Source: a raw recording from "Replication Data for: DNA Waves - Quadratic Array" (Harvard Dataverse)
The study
Cell-free polymer biophysics, with no cells or enzymes. Solutions of purified, fluorescently stained DNA are driven by pressure through a microfluidic channel holding a square array of fixed micropillars (about 18 µm pitch). DNA length, concentration, buffer and pressure vary between recordings.

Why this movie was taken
It is one of many in the collection and was not chosen for what it shows, so it may be uneventful. Here 10 kbp DNA at 422 ng/µL in 5x TE with beta-mercaptoethanol (inferred 3%) is filmed at mid-array (inferred from the file name) while driving pressure is changed from 0 to 2000 mbar; when is unknown. Single panel, widefield fluorescence, 10x. Grey is DNA-bound dye (YOYO-1 per the paper); brightness roughly follows local DNA amount and illumination. Pillars and walls are dark. 475 frames, 63.1 ms apart, 0 to 29.93 s; exposure 19 ms; about 2.13 µm/pixel (inferred). Raw frames were averaged in time bins, blurring fast motion, and resized from 512 to 384 px. Contrast is fixed within this movie (gamma 0.8), so brightness cannot be compared with others. Flow direction is not recorded, fluid can pass several pillars between frames, and single molecules are not resolved.

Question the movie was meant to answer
How is DNA fluorescence distributed across the pillar array, and does it change over time during a recording in which the driving pressure is changed?

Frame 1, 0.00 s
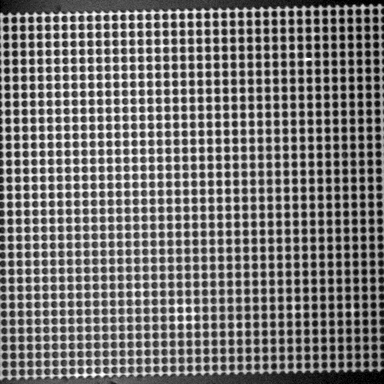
The system is a crowded solution of double-stranded DNA filling the spaces between fixed micropillars, with no cells or enzymes to act on it. Each 10 kbp molecule is a flexible chain with a contour length of about 3.4 µm, somewhat longer with intercalated dye. At rest it coils to well under a micrometre, far smaller than the gaps. Under similar conditions λ DNA, about five times longer, is roughly four times above its overlap concentration at 400 µg/mL (PMC10893274), so these shorter coils probably overlap only slightly to a few-fold, enough to hinder one another and store some elastic stress. Pressure-driven flow should shear and stretch chains as they pass pillars, while thermal motion recoils them. In other viscoelastic polymer flows, when stretching outpaces relaxation, elastic stress can destabilise the flow and redistribute polymer. The recording asks whether changing the pressure does this here.

For now, DNA fills the array almost evenly: YOYO-1 signal is similar from gap to gap, with no bands or depleted zones spanning many pillars. The gentle dimming toward one side and the corners is probably uneven illumination. A few brighter local spots, including a short streak between pillars and a diffuse patch around several others, may be DNA clumps or trapped material. This even state fits resting fluid or stable flow; one frame cannot tell which, nor the pressure.

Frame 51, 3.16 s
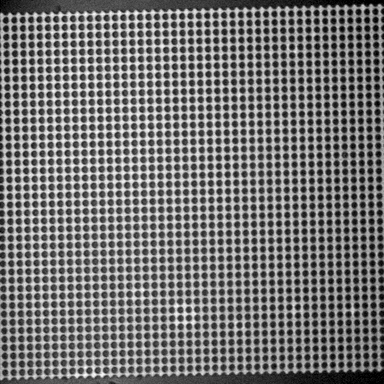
The DNA solution is creeping along the pillar rows for most of this interval, and at its very end something sets it in fast motion. The bright streak, probably a DNA aggregate, slides along its lane toward the dimmer side of the array by a little over one pillar spacing in 2.65 s, about 8 µm/s. It is still there at 3.09 s and gone at 3.16 s, as expected if a pressure rise swept it away. Its steady drift shows that it was mobile, so the earlier suggestion of trapped material does not fit it.

In the same 63 ms the YOYO-1 signal in the open lanes between rows falls by about 10%, alike across the whole array, while the gaps between pillars of the same row stay as they were. If flow follows the rows, the lanes are where chains are sheared hardest. Chain alignment that lowers dye excitation could therefore dim them at once. A change in lane depth or pillar shape under pressure, or DNA carried out of the lanes, is also possible.

The diffuse patch stays put, so it is probably stuck to the device. No bands spanning many pillars have formed.

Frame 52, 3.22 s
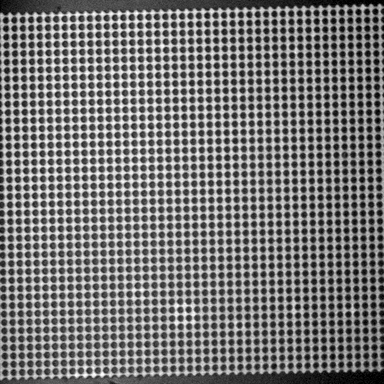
The DNA solution is rebounding partway from the jolt of a moment ago, so it is not yet in a steady state. In these 63 ms the lanes between rows regain about a third of the YOYO-1 signal they lost, leaving them some 7% below their resting level. The gaps between neighbours in the same row dim by about 3%, and many pillars seem to carry small dark points facing those gaps. If flow follows the rows, these gaps are the sheltered zones just upstream and downstream of each pillar.

Opposite changes in lanes and gaps do not suit a simple loss of focus, which should affect both alike in a square array. They fit flow reorienting chains or shifting DNA between lanes and sheltered zones. Pillars flexing as a pressure front arrives could also contribute; pillars in similar devices are slightly squeezed sideways at high flow (PMC10893274). One frame cannot show whether the change lasts.

The stuck patch resists the flow so far, and the change repeats almost equally across the array, so there are still no bands.

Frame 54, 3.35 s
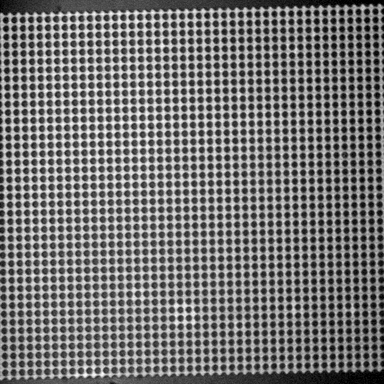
The DNA solution is dimming again as flow takes hold, and both kinds of space between pillars are losing signal. By 3.35 s the lanes between rows have fallen back to about 10% below their resting YOYO-1 level, and the gaps between row neighbours to about 3% below, alike over most of the array. Faint dim lines run from pillar to pillar. The first dip was therefore the start of a lasting response with a brief rebound in it.

A 10 kbp coil probably diffuses less than a micrometre in this time, too slowly to empty gaps several micrometres wide, so flow must be involved if DNA is leaving. The lanes lose most, so the response is not simply depletion of the sheltered zones. Chains aligned and stretched in the strong lane shear may absorb less exciting light, and the fluid entering may carry slightly less DNA.

The stuck patch stays in place. Rows are only starting to differ from one another, by less than 1%, so there is no sign yet of a large-scale pattern.

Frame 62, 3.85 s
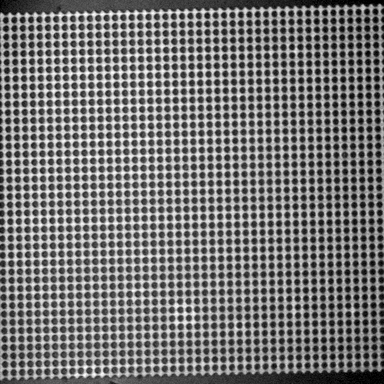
The DNA solution is now flowing fast along the pillar rows, carrying bright bodies, probably DNA aggregates, through single lanes. One trail appears at 3.41 s near a side wall and continues to the opposite end by 3.47 s; another does the same near mid-array at 3.54 and 3.60 s. Both enter from the dimmer side. A narrow break in the second trail, probably the shutter's dead time between exposures averaged into one frame, comes about 480 µm after its last end. One exposure cycle lasts about 21 ms, giving roughly 23 mm/s, nearly three thousand times the earlier creep. Exposure smears each body into a line, so the trail is a path rather than a long fibre.

The direction is opposite to the first aggregate's drift, so that drift was probably weak backflow before pressure was applied. Shear between pillars probably reaches several thousand per second, enough to stretch chains before they recoil.

The dimming bottoms out near 3.47 s, about 11% in the lanes and 5% between row neighbours, then eases. As it does, individual rows begin to differ by a percent or two along their whole length, the first sign that DNA is being sorted row by row.

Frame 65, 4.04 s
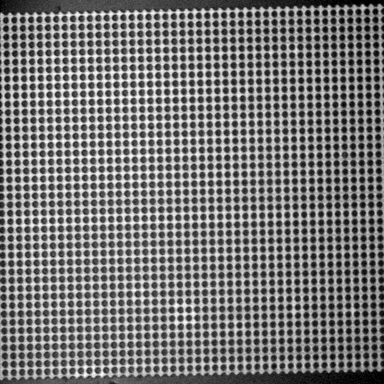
The DNA solution is recovering from its dip and settling into a flowing state that differs from rest. In these 190 ms the YOYO-1 signal between row neighbours rises from about 1% below its resting level to 2% above it, while the lanes recover only to about 7% below. DNA is therefore probably being collected in the sheltered gaps, upstream and downstream of each pillar, while aligned or thinned-out chains keep the lanes dim. In related arrays, DNA accumulates and is shed in vortices that form in these same gaps (PMC10893274), though vortices cannot be resolved here.

Rows also grow apart. Some brighten along their whole visible length while a strip near one side wall darkens, giving faint bands along the flow that differ by several percent. At more than 20 mm/s the fluid in view is replaced several times in this interval, so the bands must be maintained by what each row receives or by how each row holds DNA.

No aggregate trail crosses the array. The stuck patch continues to resist the flow.

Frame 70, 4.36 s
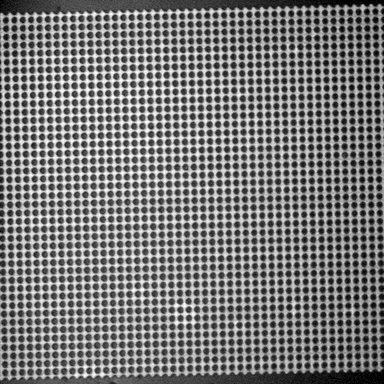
The DNA solution reaches a steady flowing state over these 320 ms. The YOYO-1 signal between row neighbours levels off about 3% above rest, while the lanes settle about 6% below. The sheltered gaps thus probably hold slightly more DNA than before flow began, rather than being depleted.

Faint bands along the rows are now established: several rows carry 3 to 5% more signal than at rest and a strip beside one side wall about 5% less, each over the whole visible length. They lie along the flow and stay in place, unlike the travelling waves that long DNA makes in similar arrays. Rows fed by slightly richer or poorer fluid upstream, or rows that trap DNA differently beside their pillars, could explain them.

The whole adjustment took about a second from the speed-up. Single 10 kbp chains probably relax in milliseconds to about a tenth of a second, so it probably reflects filling of sheltered zones, or the pressure settling, more than stretching of individual chains. The stuck patch and the bright material along one side wall hold their places.

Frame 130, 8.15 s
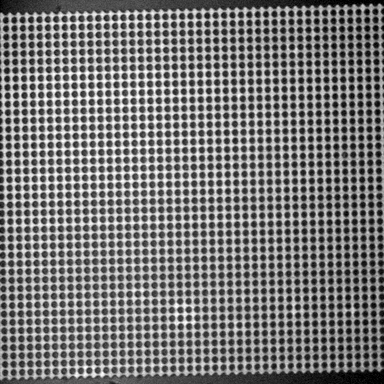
The DNA solution keeps flowing fast along the pillar rows, and the state it settled into holds. Aggregate trails cross at 4.42–4.48, 4.99 and 5.24–5.30 s, each in one lane. Those with a readable direction enter from the dimmer side. In the last, the trail's end and a dead-time break lie about 550 µm apart, which at one exposure every 21 ms gives about 26 mm/s. The trails follow their lanes without visible swerving, which supports orderly flow there.

YOYO-1 signal stays about 3% above rest between row neighbours and about 6% below in the lanes, and the faint bright and dark bands along the rows keep their places. The DNA in view has probably been replaced about a hundred times, so the bands do not belong to particular patches of fluid.

The chains probably stretch and recoil around every pillar, and stress has not turned the row-to-row differences into waves crossing the lanes. The stuck patch stays in place.

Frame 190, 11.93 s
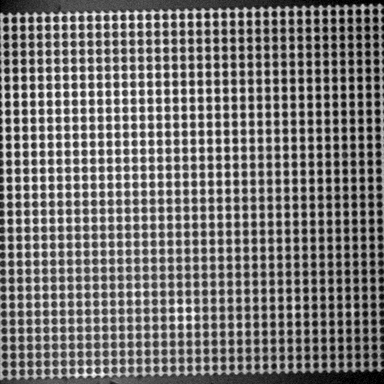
The DNA solution is still flowing fast, and its row-by-row pattern is steady apart from one local switch. An aggregate trail enters from the dimmer side at 10.98 s and fills its lane at 11.04 s, moving at about 23 mm/s, so the flow has not slowed.

At about 10.4 s one of the brighter bands, a row or two wide, loses 2 to 3% of its YOYO-1 signal along its whole length within roughly 0.2 s and stays lower. Fluid crosses the view in about 35 ms, so a change this long-lived was probably set upstream, perhaps by a trapped clump shifting and altering what that row receives. The other bands hold.

No waves cross the lanes after more than seven seconds of fast flow. In similar square arrays, waves were not seen when the DNA's contour length was shorter than the spacing between rows (PMC10893274). These 3.4 µm chains are far shorter than the 18 µm pitch, so even when stretched they cannot link one pillar to the next. The stuck patch stays in place.

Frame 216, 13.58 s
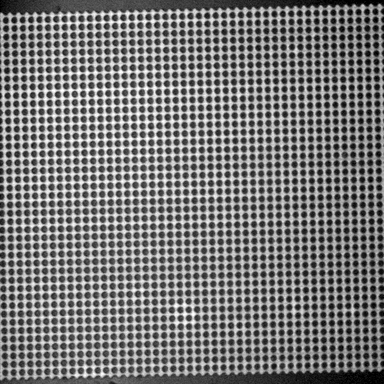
The DNA solution holds its steady flowing state until about 13.4 s, when a strip of rows starts to dim. By 13.58 s the YOYO-1 signal has fallen by roughly 3 to 5% in one lane and somewhat less in its neighbours within about 50 µm on each side, along the whole visible length. Fluid farther away is unchanged.

The dimming is confined to a few rows, so it is not a pressure or focus change, which would affect the whole array. Something upstream has probably disturbed what these rows receive, for example a clump lodging between pillars and holding back DNA. Fast flow would then carry the poorer fluid down the same lanes.

Elsewhere the faint bands along the rows keep their places, and gaps between row neighbours stay slightly richer than at rest. The crowded 10 kbp chains are probably still stretching around pillars and recoiling before stress can couple neighbouring lanes. The stuck patch neither moves nor visibly erodes.

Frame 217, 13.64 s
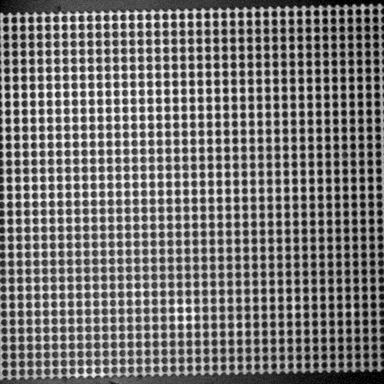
The DNA solution is still locally disturbed: the strip of dimmer rows persists through these 63 ms. YOYO-1 signal remains a few percent low in one lane and in its neighbours within about 50 µm, while rows farther off are unchanged. A brighter line along one lane beside the strip suggests that the disturbance partly shifts DNA between rows rather than simply removing it.

The effect runs along the flow and spares the rest of the array, so a change of driving pressure or focus is an unlikely cause. At speeds like those measured earlier, the fluid in view now was about 1.5 mm upstream at the previous frame. A disturbance that lasts several frames must therefore have a source beyond the view, or stretch over millimetres of fluid. A clump trapped upstream would fit but has not been seen.

Small dark points on pillars are no clearer than in ordinary frames. The stuck patch holds, and the faint bands elsewhere keep their places.

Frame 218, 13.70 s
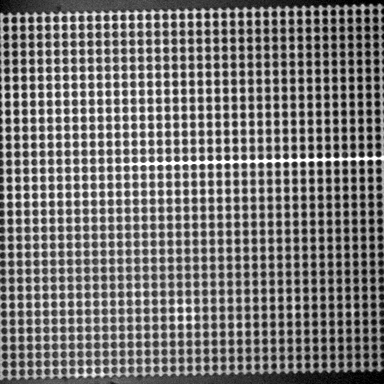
A very bright body, probably a large DNA aggregate, now arrives in the very lane at the centre of the dimmed strip, which suggests that it caused the dimming from upstream. Smeared by its own motion, it leaves a straight trail about 550 µm long, absent 63 ms earlier, running inward from the array's dimmer side and fading before the opposite edge. The aggregate therefore probably entered from that side, in the same direction as the earlier ones. If one body made the trail within this time bin, it moved at least 9 mm/s, compatible with the 23 to 26 mm/s of smaller aggregates.

Ahead of it the strip is still dim, while beside and behind it neighbouring rows have returned to normal or slightly above. A large clump that lodged between pillars could hold back DNA in the rows it obstructs, then release it on breaking free. That is a guess, since the lodging is out of view.

The aggregate stays in its lane. Rows more than about 100 µm away barely change, so the disturbance remains local.

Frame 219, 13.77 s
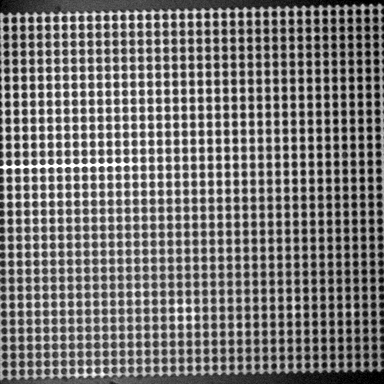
The DNA solution is still flowing fast along the pillar rows, carrying the bright body, probably a DNA aggregate, out of view. Its new trail lies in the same lane, starts about where the last one faded and runs some 300 µm to the edge opposite the array's dimmer side. Two separate aggregates lining up this way is unlikely, so its direction is now well supported and matches the earlier ones.

It leaves a wake. In the half it has already crossed, its lane is still about 5% brighter than usual, and rows within about 50 µm are 1 to 2% brighter, where moments ago they were dimmer. DNA held back upstream by a large clump would be released with it, and loose material may also trail from the clump itself. Both would follow in the same lanes.

Rows farther away hardly change, so the disturbance spreads only a few lanes sideways. The faint bands elsewhere and the stuck patch hold.

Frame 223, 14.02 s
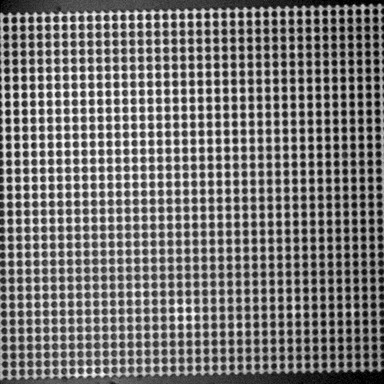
The DNA solution is recovering as the aggregate's wake fades. The trail is gone by 13.83 s, but the YOYO-1 signal in its lane is still about 4 to 5% high, most toward the exit side, and rows within about 50 µm about 2% high. The excess then falls by nearly half with each 63 ms frame and is under 1% by 14.02 s.

At speeds near 25 mm/s, fluid crosses the view in about 35 ms. The wake lasts several times longer, so simple flushing of the DNA that surrounded the aggregate cannot explain it. Enriched fluid was probably still arriving from upstream, in a tail a few millimetres long, either DNA dammed up behind the clump or material shed from it.

Even this large body disturbed only a few neighbouring lanes and set off no waves, which suggests that the flow damps such perturbations. The established faint bands and the stuck patch are unchanged.

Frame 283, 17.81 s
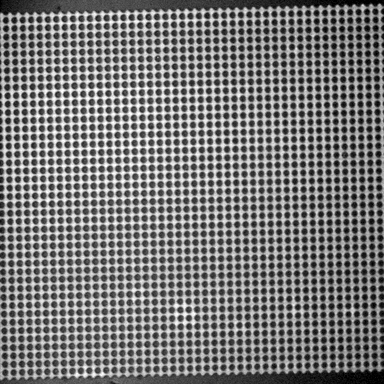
The DNA solution is still flowing fast along the pillar rows, with its settled pattern intact. Aggregates continue to cross: faint trails at 14.83, 15.27 and 16.22–16.28 s and a bright one at 15.78 s, each confined to its lane. The pair at 16.22–16.28 s shows entry from the dimmer side, as before. Breaks in one trail at 15.27 s lie almost 590 µm apart, which at one exposure every 21 ms gives about 28 mm/s. The flow has therefore not slowed since the large aggregate passed.

YOYO-1 signal stays about 3% above rest between row neighbours and about 6% below in the lanes. The faint bands along the rows remain where they formed, slightly stronger in places, so the large clump left no lasting trace.

Steady, row-aligned flow at this speed without waves fits chains too short to bridge from one pillar to the next. They probably stretch and recoil locally without coupling neighbouring lanes. The stuck patch keeps its place and extent.

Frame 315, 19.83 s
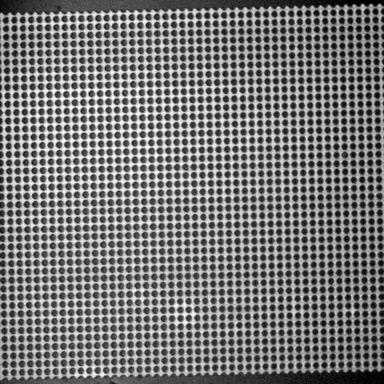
The DNA solution holds its steady flowing state until about 19.6 s and then begins to change abruptly. From 19.69 s the YOYO-1 signal falls across the array, by about 1.5 to 2% within 130 ms. The gaps between row neighbours lose part of their excess, and by 19.83 s many rows are dimming first at the end where fluid enters, on the array's dimmer side.

Such a sudden, array-wide onset resembles the speed-up at 3.16 s and probably marks another change in driving pressure, though no pressure record confirms it. If the flow is weakening, DNA held in the sheltered gaps by fast flow would start to be released, and stretched chains would begin to recoil. A rise in pressure cannot be excluded from these frames alone.

Before the change, the faint bands along the rows were as strong as at any time, and they are still present at its start. The stuck patch and the side-wall material keep their places.

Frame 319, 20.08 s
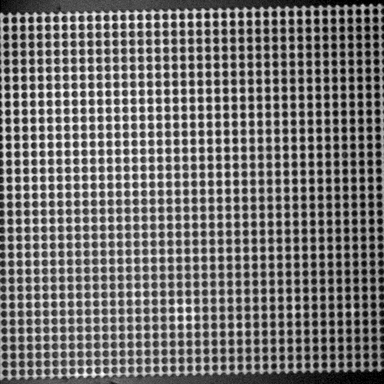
The DNA solution is slowing, and a front of dimmer fluid sweeps through the array. In many rows the YOYO-1 signal drops first at the end where fluid enters and reaches the far end 0.2 to 0.3 s later, so the dimming travels with the flow at a few millimetres per second. By 20.08 s the lanes have lost about 2% and their crossings about 5% since the change began, and the gaps between row neighbours are back near their resting level.

An aggregate gives an independent speed. It enters from the dimmer side at about 20.01 s and covers some 450 µm in the 20.08 s frame, in dashes about 150 µm apart, one per exposure cycle. That is roughly 7 mm/s, against 23 to 28 mm/s before, so the driving pressure was probably cut.

The sheltered gaps lose their extra DNA as the flow weakens, which supports the idea that fast flow had been holding it there. Why the incoming fluid is dimmer is unclear; DNA may be trapped or unevenly delivered upstream. The faint bands persist for now.

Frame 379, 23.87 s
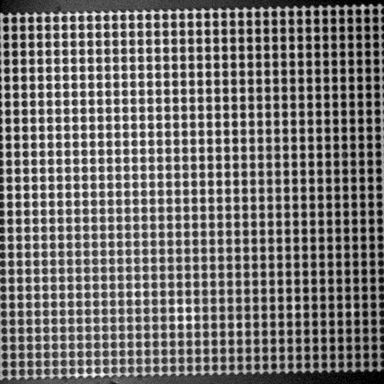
The DNA solution relaxes as the flow dies down, and the pattern built by fast flow fades. The aggregate seen entering leaves by 20.14 s, and no fast trail follows. Overall YOYO-1 signal reaches its lowest near 20.3 s and then climbs slowly. Lanes recover from about 8% to 3% below rest, while gaps between row neighbours hover near or just above it.

The bands along the rows, which differed by about 2.4% on average before the slowdown, shrink to about 1% by 21.5 s and to roughly half that near the end. Fast flow must therefore have kept them up. Once it weakens, sideways mixing by diffusion over a pitch would take minutes, so the bands more likely vanish because the differences carried or trapped in each row are no longer renewed.

The recovery takes seconds, far longer than these chains need to recoil. The flow is therefore probably decaying gradually, perhaps as stored pressure in the soft device and tubing leaks away. The stuck patch and the side-wall material keep their places.

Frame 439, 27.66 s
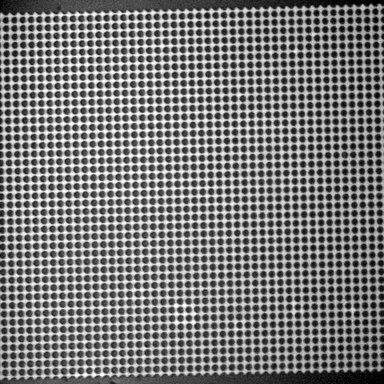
The DNA solution is now creeping, and the sheltered gaps beside the pillars are losing DNA. From about 24 s the YOYO-1 signal between row neighbours falls steadily from its resting level to about 6% below it by 27.66 s, while the lanes and their crossings rise to about 3% above rest. All rows change alike.

Two slow bodies report the speed. A faint bright one, and a dark one that may be a particle without DNA, drift along their lanes from the dimmer side at about 0.5 mm/s between roughly 24.1 and 25.6 s. A fainter one later moves at about 0.35 mm/s, so the flow is still weakening in its former direction.

In related arrays, stable dead zones depleted of DNA are the first pattern to form as flow rises from zero (PMC10603618); here the same pattern probably appears on the way down. Lanes and gaps change in opposite directions, which argues against a focus shift alone, although chain relaxation may also brighten the lanes. The opposite pattern under fast flow suggests that the gaps collect DNA only when driven hard.

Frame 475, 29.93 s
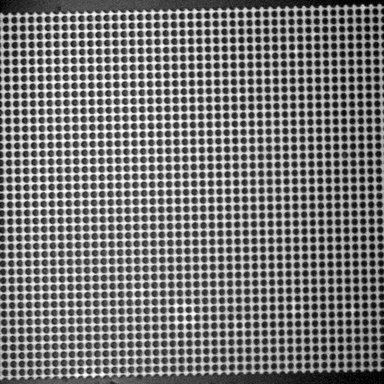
The DNA solution is returning toward rest. The depletion between row neighbours, deepest at about 27.5 s, eases from about 6% to 4% below the resting YOYO-1 level, and the extra signal in the lanes shrinks a little. No moving body is clear enough to give a speed, but a pattern that flow creates and that now heals over seconds suggests that flow has nearly stopped. Coils diffusing about a micrometre per second could refill gaps a few micrometres wide in this time.

Across the recording, aggregates showed fast, row-aligned flow of about 23 to 28 mm/s from 3.4 to at least 16.3 s, slowing to 7 mm/s at 20.1 s and about 0.5 mm/s near 25 s. Fast flow left slightly more DNA between row neighbours, dimmer lanes and faint steady bands along the rows; slow flow reversed the first two, and the bands faded. Waves across the lanes never appeared, as expected for chains shorter than the pillar spacing. Fluctuations shorter than the exposure, or averaged out within time bins, could be missed. The stuck patch still holds its place.

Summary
Pressure pushes a crowded solution of short, coiled 10 kbp DNA past fixed pillars. Flow should stretch the chains, and thermal motion recoils them. From 0 to about 3.1 s a probable DNA aggregate crept along one lane at about 8 µm/s. At 3.16 s it was gone and the YOYO-1 signal in the lanes fell by about 10%, marking the start of fast flow in the opposite direction. Aggregate trails gave 23–28 mm/s between 3.5 and 15.3 s, and trails continued to 16.28 s. By about 4.4 s the DNA had settled: lanes about 6% below rest, gaps between row neighbours about 3% above, and faint fixed bands along the rows. A large aggregate at 13.70–13.77 s was preceded by a dimmer strip and followed by a brighter wake, both a few lanes wide. From 19.69 s flow slowed, to about 7 mm/s at 20.1 s and 0.5 mm/s near 25 s. The bands faded, and the row-neighbour gaps fell to about 6% below rest by 27.5 s, then partly recovered.

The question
DNA fills the array almost evenly, but its distribution does change with flow, by several percent. Fast flow (about 4.4–19.6 s) dims the lanes, enriches the gaps between row neighbours and sustains bands along the rows that differ by up to about 10% between extremes. Slow flow (about 25–28 s) does the reverse in lanes and gaps. No travelling waves cross the lanes. The broad dimming toward one side is probably illumination. The onset at 3.16 s and slowdown from 19.69 s were probably a pressure rise and a cut, but pressure was not recorded frame by frame. Signal is not purely DNA amount, since chain alignment, pillar deformation or focus could contribute. Fluctuations faster than the exposure or bins could be missed.

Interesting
First, the gaps between row neighbours hold more DNA in fast flow and less in slow flow than at rest. Dead zones depleted of DNA form at low flow in related arrays (PMC10603618), and vortices there collect DNA at higher flow (PMC10893274). I am confident of the sign of the change, less of its cause. Confocal imaging with polarised excitation, and a small-dye control, would separate concentration from alignment.

Second, the bands follow the rows, stay fixed for 15 s and fade within seconds of the slowdown. They could come from uneven supply upstream or from rows trapping DNA differently. I am confident that they exist, not why. Imaging the array entrance, and repeating the pressure step, would show whether the same rows brighten.

Third, no waves appear even at about 25 mm/s. In similar arrays, DNA shorter than the row spacing made none (PMC10893274), and these 3.4 µm chains are far shorter than the 18 µm pitch. This fits well but is one movie; longer DNA at matched speed and concentration would test it.

